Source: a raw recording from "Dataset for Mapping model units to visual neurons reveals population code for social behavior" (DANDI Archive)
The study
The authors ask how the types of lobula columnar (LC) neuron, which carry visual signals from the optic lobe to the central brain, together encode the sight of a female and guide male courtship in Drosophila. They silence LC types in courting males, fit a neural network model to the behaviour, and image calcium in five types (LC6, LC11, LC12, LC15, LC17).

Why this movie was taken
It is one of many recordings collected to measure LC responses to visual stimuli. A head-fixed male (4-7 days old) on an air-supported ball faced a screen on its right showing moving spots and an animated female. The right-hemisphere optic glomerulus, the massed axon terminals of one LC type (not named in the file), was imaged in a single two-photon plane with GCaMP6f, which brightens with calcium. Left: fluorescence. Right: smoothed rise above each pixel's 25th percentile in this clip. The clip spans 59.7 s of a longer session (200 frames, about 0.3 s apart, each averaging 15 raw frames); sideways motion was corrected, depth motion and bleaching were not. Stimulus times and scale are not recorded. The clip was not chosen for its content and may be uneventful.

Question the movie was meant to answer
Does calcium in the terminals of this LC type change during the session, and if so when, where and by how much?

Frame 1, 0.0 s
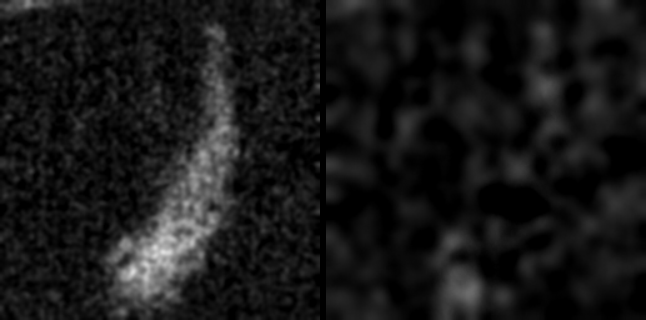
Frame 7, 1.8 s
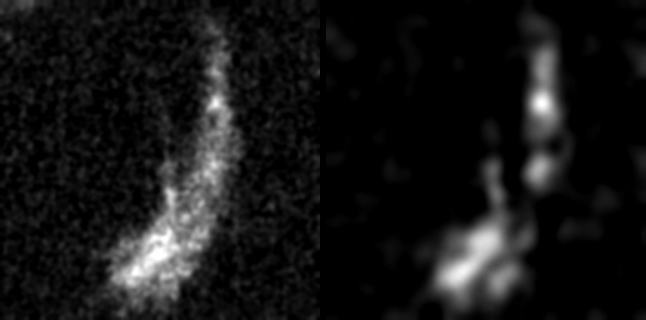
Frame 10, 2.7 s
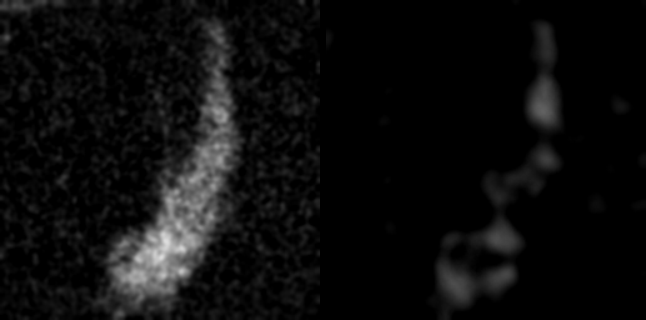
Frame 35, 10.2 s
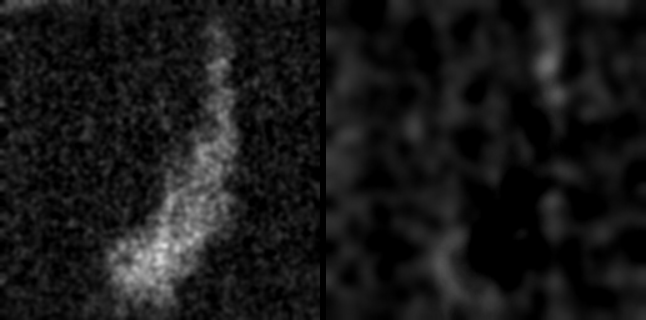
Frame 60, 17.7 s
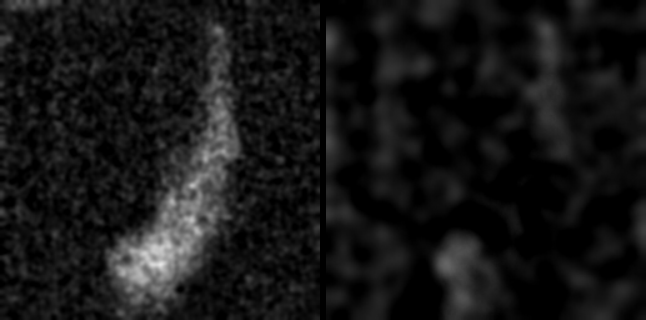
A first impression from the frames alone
The first two bursts begin as the whole field darkens, giving a possible built-in stimulus marker. Seen: background outside the glomerulus falls evenly near 2 s and from 7.2 to 8.7 s, and terminals brighten early in each dark period. At 8.4 s the terminals are already quiet although the field is still dark. Inference: the offset may be stray screen light lost when something dark or large appears, and the cells respond to onset rather than to the sustained state. The pulses at 27.3 to 30.0 s came without comparable darkening, so they would need another drive. Laser or detector fluctuation is an alternative for the darkening.

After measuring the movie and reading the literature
Leaked screen light may mark growing dark spots
Twice in the first nine seconds the whole picture loses a constant amount of light, probably because a growing black spot covered the fly's screen, and both times (2 of 2 in this fly) the visual nerve endings brighten during the darkening; in the one trial where the darkness then holds steady they fade.

Two bursts of calcium in a male's LC terminals coincide with a darkening of the whole picture. Two things could not be tested: no stimulus log exists, and expansion and dimming of a black spot occur together.

The darkening is real. Tissue-free pixels fall below every other frame in only two episodes, near 2.4 s and 7.2-8.7 s. Bright and dim tissue lose a similar amount. In another fly whose terminals do not respond, tissue brightness keeps a slope of 0.96 while 30 units are subtracted, and noise variance falls from about 270 to 176. Light other than fluorescence was therefore lost; laser power was not. One measurement disagrees: main-movie tissue noise did not fall in frames 27-29, when calcium was changing.

The likely source is projector light reaching the green detector, reduced when black covers the screen. The Methods list a spot growing linearly at four speeds. With one gain and assumed 2 s trials, 40 then 80 deg/s fits both dips (R2 0.991; next pairing 0.873). Freed parameters are not unique. Across four flies there are 7 clear dips: a growing-spot shape beats a step in 5, one of these modestly and one without settling the speed; 2 are step-like, as a fast loom would be.

After correction the terminals rise 39% and 26%, larger than in any of 160 other windows of the clip. In the second trial they have faded to 6-8% while the field stays dark. A second fly, rec_16055780, also declines during a held dip; the other two rising trials cannot test this. So the reader's "onset, not sustained state" holds in 2 of 2 testable trials, and response to expansion is the likelier form.

Across movies 4 of 7 dips have a terminal rise, in two flies, and 3 of 7 have none, in two others. A dip does not by itself create a rise. Cell type may explain the difference, but the files do not name it. The spatial match between the two bursts (0.83) is weak evidence, since a later pulse matches at 0.69 and 0.74. Later pulses without dips may be a fictive-female block; the 10 s repetition is weak.

The biology is known: the source paper's caption reports LC15 responses to enlarging spots, and Wu et al. 2016 showed loom responses in LC6 and LC16. Stimulus bleed-through is a known nuisance. What remains is practical: in these archived files it can mark large-spot trials, and analyses should subtract it.

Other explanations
1. Laser power loss: predicts loss proportional to brightness. Tissue losing about 40% in rec_16055784 would have slope near 0.6; it is 0.96. Below 0.01.
2. Electronic baseline shift: predicts unchanged noise. Noise falls in main background and in rec_16055784 tissue; main tissue triplets do not show it, with calcium changing. 0.03.
3. Other light (room, door, rig): predicts arbitrary shapes and durations. Dips last about 1.2-2 s in four sessions and 5 of 7 favour a growing-spot shape; the two steps alone could not exclude it. 0.04.
4. Published loom (80 to 180 deg, r/v 10-80 ms): by hand about 0.1 s or less, so a near-step. Does not fit A; B prefers growth (0.990 against step 0.950). Suits the two step-like dips.
5. Terminal rise from display or depth motion: uncorrected core rises about 25% in A while the pedestal falls, so the offset works against it. Depth motion is uncorrected and could contribute; in rec_16055779 the core falls beyond the offset and stays low after the dip. 0.05 for the main movie.
6. Chance overlap: 0 of 160 windows match either main rise; unlikely there, less secure for the second dip in rec_16055780 (3.3%).
7. Response to dimming: untested here. Wu 2016 found moderate, smaller responses to luminance-matched darkening in LC6 and LC16.

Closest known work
Nearest: PMC11136655 (Cowley 2024, opened, passages): same data and stimuli, with responses to enlarging spots captioned for LC15; no mention found of leaked light.
PMC5293491 (Wu 2016, opened, passages): LC6 and LC16 respond to dark looms and less to luminance-matched darkening; LC11 prefers small objects. Same kind of response, known cell types; the stimulus display was filtered to limit overlap with GCaMP.
PMC7515906 (opened, passages): bleed-through of stimulus light into two-photon detectors in Drosophila, treated as contamination to be filtered out.
PMC9041195 (abstract only): crosstalk of stimulation light solved by interleaving.
PMC7744102 (abstract only): LC6 is loom-responsive.
What is left as new: reading leaked light in these archived files as a record of large-spot trials.

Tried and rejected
Laser loss (slope near 1). Baseline shift (noise falls, with one contrary tissue measure). Local shading (ten bands similar). Free-parameter speed fits: not unique, not used as evidence. Map similarity as evidence that A and B are special: dropped, since a later pulse resembles them nearly as well. The 9.9 s repetition: 0.22-0.23 over 18.6-52.5 s, higher only in narrower windows. Naming the LC type: no basis.
Could processing make the dips? Motion correction, smoothing and fixed contrast are applied the same way throughout and cannot remove a constant amount from all pixels; clipping at black hides part of the drop, so background was corrected with upper quantiles, and dim tissue was used in rec_16055784 and rec_16055779. Averaging 15 raw frames blurs step edges over one 0.3 s frame, which the fits include; it cannot stretch a step into a 1-2 s ramp. The right panel is measured against a per-pixel baseline, so it understates terminals in the dips. Choosing a 60 s excerpt limits the number of trials. First script failed for a missing module.

